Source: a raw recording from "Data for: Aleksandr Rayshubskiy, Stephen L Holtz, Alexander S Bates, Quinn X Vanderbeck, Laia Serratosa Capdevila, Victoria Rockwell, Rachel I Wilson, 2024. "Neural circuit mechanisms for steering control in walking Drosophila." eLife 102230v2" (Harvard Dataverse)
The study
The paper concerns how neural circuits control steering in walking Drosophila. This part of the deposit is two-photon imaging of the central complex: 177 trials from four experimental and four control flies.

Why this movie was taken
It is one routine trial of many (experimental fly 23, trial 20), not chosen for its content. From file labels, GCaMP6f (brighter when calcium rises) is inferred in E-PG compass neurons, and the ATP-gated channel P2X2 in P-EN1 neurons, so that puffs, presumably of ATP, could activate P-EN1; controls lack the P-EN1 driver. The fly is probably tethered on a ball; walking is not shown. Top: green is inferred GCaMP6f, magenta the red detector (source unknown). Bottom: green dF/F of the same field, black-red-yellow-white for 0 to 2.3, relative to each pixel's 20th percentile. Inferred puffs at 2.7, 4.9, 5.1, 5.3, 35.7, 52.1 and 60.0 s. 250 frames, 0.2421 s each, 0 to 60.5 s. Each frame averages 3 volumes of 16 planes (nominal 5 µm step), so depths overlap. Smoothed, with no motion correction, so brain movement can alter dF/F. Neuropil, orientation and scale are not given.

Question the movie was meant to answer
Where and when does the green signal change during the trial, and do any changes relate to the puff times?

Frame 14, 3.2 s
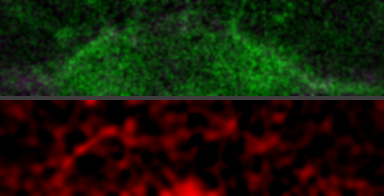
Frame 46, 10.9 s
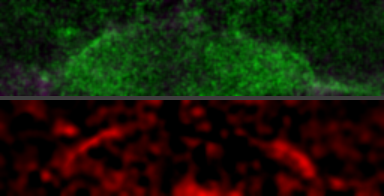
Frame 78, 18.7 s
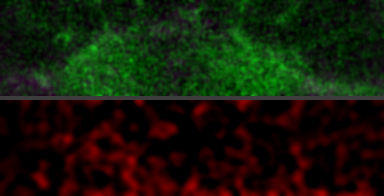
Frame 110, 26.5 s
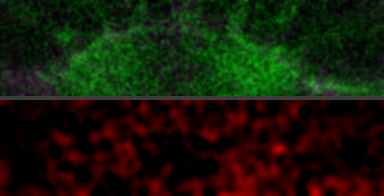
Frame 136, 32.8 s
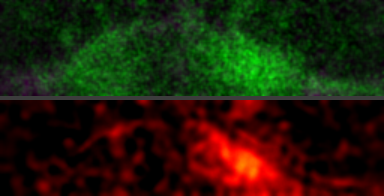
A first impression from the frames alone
After each isolated puff the mound loses its E-PG calcium while the gap lights up. Seen in the frames: around 2.7-3.2, 35.7-36.2 and 52.2-52.7 s, calcium already present in the flank-bearing mound collapses as a patch rises in the gap (36.2 and 53.5 s show it clearly). The gap also rises after the 4.9-5.3 s cluster, when the mound was already quiet. The puff-free jolt near 28 s produced no such exchange. Established elsewhere: P-EN neurons excite E-PG cells at an offset, and the ring holds one bump. Inference: driving P-EN1 may force the bump to one fixed ring position rather than shift it by a constant angle. A forced destination would be more informative than a simple rise. Caveats: movement accompanies all three exchanges, the puff times are inferred, and a similar gap patch appeared without a puff at 16.5 s.

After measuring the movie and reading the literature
Puffs throw the fly's compass to one place
In one fly, all nine puffs meant to activate cells feeding its internal compass sent the compass activity to the same place wherever it had been, as the source paper already says tends to happen; the fly in this movie shows a weaker version.

The fly compass is a ring of E-PG neurons holding one patch, or bump, of activity. Puffs were meant to drive P-EN1 neurons, which feed it. The first reader saw activity leave the right mound after isolated puffs while the bottom gap brightened.

What cannot be settled here comes first. Walking data and separate planes are absent, so turning and axial motion are untested. In this fly the brain starts to move before the logged puffs, and all isolated puffs start from the same mound, so a fixed destination cannot be separated from a fixed shift.

The exchange follows three of three scorable isolated puffs. Mound signal fell 0.63, 0.37 and 0.73 dF/F and the gap rose 0.19, 0.57 and 0.35 at 2.7, 35.7 and 52.1 s. The first rise is only at the 95th percentile of puff-free times, and at 2.7 and 52.1 s the mound was already fading. The cluster raised the gap by 1.22 with no mound to empty. Post-puff maps agree (r 0.69 within the ring; none of 185 circular shifts matched), though a spontaneous visit at 16 s looks similar. A puff-free jolt at 28 s did nothing.

Fly 17 carries the weight. In nine of nine puffs over two trials, activity landed at the same lower-right place (ends -30 to -49 degrees), from starts on the left, right or top. In trial 16 the shifts were -60, -103, 168 and -158 degrees, which rejects a constant shift in that fly. Post-puff maps correlate at 0.98, with little motion. Overlapping planes and a cropped lower ring make angles approximate, but cannot readily create these moves.

Controls are not perfectly clean. Their post-puff maps agree weakly (r 0.16 and 0.30). That is within chance by random times (p 0.15, 0.12), but near the top of circular shifts (3 of 113, 1 of 129). Some fly 01 puffs are followed by a patch at its usual bottom position, as many puff-free times are too. The paper calls such control jumps rare and likely coincidental.

The reader's inference is therefore supported for fly 17 and plausible for fly 23; two experimental flies were sampled. Competition emptying the old site is inferred, not seen.

It is not new. The paper reports ATP-evoked bump jumps (Fig. 4 captions), and its Methods say the bump "tended to jump to the same location in every trial", with puffs timed to maximise the jump. Only the measurement of constancy is added.

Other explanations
(a) Brain motion or focus change mimics the exchange: about 10% for fly 23, under 3% for fly 17. For: large displacement precedes each isolated puff; axial motion untested. Against: survives in-plane registration, the 28 s jolt does nothing, fly 17 moves little. (b) Spontaneous bump rotation, puffs coincidental: about 10% for fly 23 overall, higher for 2.7 s (mound already falling; 16 s visit). Against: 0 of 185 circular shifts match; fly 17, 9 of 9. (c) Constant-angle shift: under 3% in fly 17 (shifts differ widely, one end); cannot tell in fly 23. (d) Puff acts without P2X2 in P-EN1 (pressure, leak expression): about 5%. For: slight control agreement, circular-shift 3/113 and 1/129. Against: random-time null p 0.15 and 0.12, control r 0.16-0.30 against 0.98 in fly 17, and the paper's rare jumps in controls.

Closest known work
Nearest paper opened: PMC12279373 (passages and a Methods section). Same dataset, genotype and jump; the fixed landing place is stated in Methods. Left over: only numbers for how constant the landing is and how the shift varies with the start, in one fly. Green et al. 2019, cited there for the stimulation procedure and as previous evidence of the jump: not found in searches, not opened. PMC5440168 (title and abstract opening only, not opened): neurons encoding heading and angular velocity that connect to compass neurons; no fixed jump in that text. PMC10881397 (passages): P2X2/ATP in the bridge on PFL2 cells, behavioural readout. PMC10881393 (passages): E-PG phase and goal steering; no P2X2 jump in passages found.

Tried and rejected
Motion as sole cause (registered traces and 28 s jolt; low-motion fly 17). Fading mound as sole cause (steeper fall and gap rise after puffs, but much of the fall at 2.7 and 52.1 s precedes them). Constant angular shift (rejected in fly 17). Red channel as puff marker: no clear transient. Projection and processing: overlapping planes, three-volume averaging, smoothing and field crop blur position and hide the lower ring, and the per-pixel 20th-percentile baseline inflates dim pixels; axial motion could add to fly 23's small gap changes. These cannot readily make fly 17's large puff-locked moves between distant ring sites. Averaging also limits timing to about 0.24 s. Green near 255 may saturate, and display gamma was inverted, so amplitudes are approximate. Registration outside the main movie is integer-pixel.

